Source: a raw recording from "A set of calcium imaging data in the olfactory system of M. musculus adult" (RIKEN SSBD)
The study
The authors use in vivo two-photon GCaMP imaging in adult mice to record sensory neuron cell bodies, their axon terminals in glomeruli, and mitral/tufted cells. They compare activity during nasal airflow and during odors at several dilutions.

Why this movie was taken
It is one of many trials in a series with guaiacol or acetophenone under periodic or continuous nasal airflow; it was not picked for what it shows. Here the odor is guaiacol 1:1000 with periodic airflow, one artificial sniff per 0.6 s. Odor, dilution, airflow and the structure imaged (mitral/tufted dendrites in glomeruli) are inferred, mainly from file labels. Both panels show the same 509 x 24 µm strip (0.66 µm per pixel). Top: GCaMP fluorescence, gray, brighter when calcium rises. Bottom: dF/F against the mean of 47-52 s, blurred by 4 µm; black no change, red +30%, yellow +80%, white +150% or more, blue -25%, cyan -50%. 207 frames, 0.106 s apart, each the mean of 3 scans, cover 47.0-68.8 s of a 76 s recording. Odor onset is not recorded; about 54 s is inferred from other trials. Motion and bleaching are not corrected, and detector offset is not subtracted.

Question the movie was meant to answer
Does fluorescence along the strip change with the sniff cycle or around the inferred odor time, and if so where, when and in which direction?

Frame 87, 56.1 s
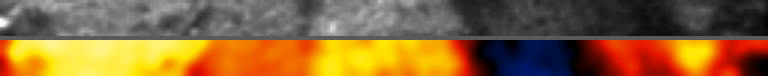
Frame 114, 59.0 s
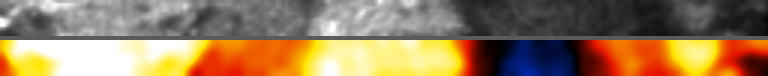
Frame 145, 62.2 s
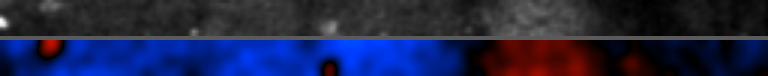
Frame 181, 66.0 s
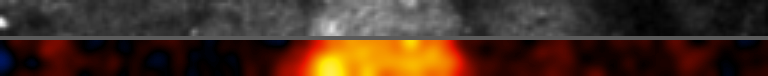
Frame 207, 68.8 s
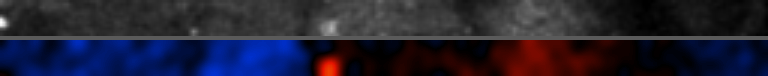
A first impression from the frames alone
One odor-excited glomerular region gains strongly amplified airflow responses after odor, built up over several sniffs. Seen in frames: after the odor volleys the middle tufts fall below their mean. From 62.5 s they respond to each sniff at about 20%, then 46%, 58% and 63% above the mean by 64.3 s, and still reach about 64% at 68.5 s. Clean-air peaks were under 20%. The gain stops at the middle region's borders. The far group had an equally large odor response but only returns to cycling around or below its mean. Inference: simple residual odor should be strongest just after offset and then decline, so a silent second followed by build-up and a plateau fits it poorly. Possible causes are recovery from adaptation into sensitized sensory neurons, loss of presynaptic inhibition, or lasting mitral/tufted excitability. Residual odor on a high-affinity receptor that first has to recover from adaptation is still possible. The earlier notes report the same delay with acetophenone, and no rhythmic gain under continuous airflow.

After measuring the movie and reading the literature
Odor leaves one glomerulus over-responding to clean-air sniffs
In three of three recordings with rhythmic airflow, one odor-activated patch of a mouse olfactory bulb went nearly quiet when the odor stopped and then, over several sniffs, came to answer each puff of presumed clean air more than twice as strongly as before; whether leftover odor or a real change in sensitivity causes this is untested.

What cannot be decided comes first. Whether the air after odor is truly clean was not measured, there is no blank-valve trial, and sensory terminals were not imaged, so the cause of what follows is untested.

Glomeruli each collect input of one receptor type, and the output-cell dendrites inside them (structure inferred) follow each artificial sniff. In movie 119 the middle region swings by about 43% per sniff before guaiacol and by about 100% from 65 s on. Between these it drops below baseline, nearly stops following the sniff, and climbs to full size over four to five sniffs. The gain is 2.46-fold in 119 and 2.28-fold in both acetophenone trials, so 3 of 3 periodic movies, while the adjacent mid-left region stays at 0.81-0.98. Neither of two continuous-airflow movies shows a rhythm afterwards. Motion, saturation and three-scan averaging cannot explain this. It is one glomerulus, probably of one animal, with guaiacol and periodic air seen once.

The first reader's claim of restriction needs narrowing. The far region also gains in 3 of 3 periodic movies (1.4-2.2-fold) and the left in the 2 acetophenone movies, only later.

The reader judged that build-up fits residual odor poorly. That does not follow: sniff responses in odor-excited regions are suppressed just after odor, and recovery from this could turn a steady or fading trace into a growing response. Some evidence favors trace odor. The middle response becomes earlier in 3 of 3 movies, towards odor timing, even while its gain is still near one. Left membership depends on the odor. Continuous-air guaiacol leaves a small tonic rise in middle and far but hardly left. In 119 the middle alone clearly exceeded its airflow prediction just before the main odor response, by 17% against a held-out maximum of 9%, but this was found after the fact and in 1 of 3 movies.

Other evidence goes the other way. The far region gains in 3 of 3 movies without becoming earlier, and the left in 119 becomes earlier without gaining. The middle gain is nearly equal for two odors at different dilutions and does not fade over four seconds. Acetophenone under continuous air leaves no tonic rise. I therefore give trace odor about 60%, real sensitization about 28%, and a flow or contaminant change about 10%.

The nearest paper I opened reports weaker odor responses after long odor exposure, the opposite direction. An 'afterimage' paper and the probable source paper could not be read. What remains possibly new is the delayed growth sniff by sniff, as an observation.

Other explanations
(a) Real sensitization of the airflow response (sensory neurons, lost presynaptic inhibition, or mitral/tufted excitability): about 28%. For: same size after two odors, plateau, no rhythm or tonic trace after acetophenone in continuous air, far region gains without shift to odor timing. Against: odor-dependent left region; timing change in the middle, though sensitization could also advance a response. Needed test (terminal imaging, odor sensor) cannot be run.
(b) Changed flow, solvent or contaminant after valve switching: about 10%. For: same glomerulus for both odors. Against: mid-left 0.81-0.98x and the suppressed region 0.63-0.74x do not grow. Needed test (blank valve) not available.
(c) Motion, focus, saturation, display or averaging: under 2%.
(d) Recovery from suppression alone: rejected as the whole cause, because gain passes 1 and holds above 2 in 3 of 3 movies; it probably explains much of the delay.

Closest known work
Nearest opened: PMC4585128 (keyword passages). Same: glomerular GCaMP responses in anesthetized mice before and after odor, attributed to the sensory periphery. Differs: 30 s odor lowers later odor responses for minutes; here clean-air responses grow within seconds. Left as new: delayed, sniff-by-sniff growth of presumed clean-air responses.
Nearest by title, not opened: Patterson, Lagier & Carleton 2013 (PMC3761593, tried; title seen), reporting an odor afterimage. It could already contain such responses; I cannot say.
PMC8474650 (passages): mitral/tufted adaptation, partial input recovery by 6 s; no clean-air gain in the passages read.
PMC3578271 (passages): juxtaglomerular cells with transient odor-offset responses; not repeated per sniff.
PMC7378796 (passages): airflow-locked baseline activity in the same pathway; no post-odor gain in the passages.
PMC3027679 (passages): rat mitral/tufted cells entrained by nasal airflow; no post-odor gain in the passages.
PMC4672005 (passages): adaptation and concentration; cites the afterimage paper.
PMC9352350 (passages): glomeruli with very low thresholds, including for acetophenone, and washing against odorant adsorption; makes trace odor plausible.
PMC13304163 (passages): intermittent odor pulses; no post-odor gain in the passages.
PMC10957668 (opened, no match). PMC4299258 (tried, not open).

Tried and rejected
Motion, saturation, duplicates, bright-spot contamination. Pure amplitude rescaling of the middle response: rejected, timing changes at gain near 1. Phase advance as a general mark of gain: failed, 5 of 8 gaining region-movies. Gain set by odor response size: weak, r 0.19-0.47 across odor-excited columns. Early trace-odor response: 1 of 3 movies. Carry-over between trials: pre-odor middle amplitude is no larger in 116 than 115; trial spacing unknown. First waveform script failed on syntax. Ten searches found no report of the effect.
Raw-data handling: each frame averages 3 scans and gives 5.7 samples per sniff, which can blunt peaks but does so equally before and after; it cannot make a 2.3-fold gain in one region beside an unchanged neighbour. Shifts in ms come from fits finer than the 106 ms frame. Undocumented black level alters percentages more than the before/after amplitude ratio. The excerpt (47.0-68.8 s of 76 s) hides how the gain decays and all earlier baseline.

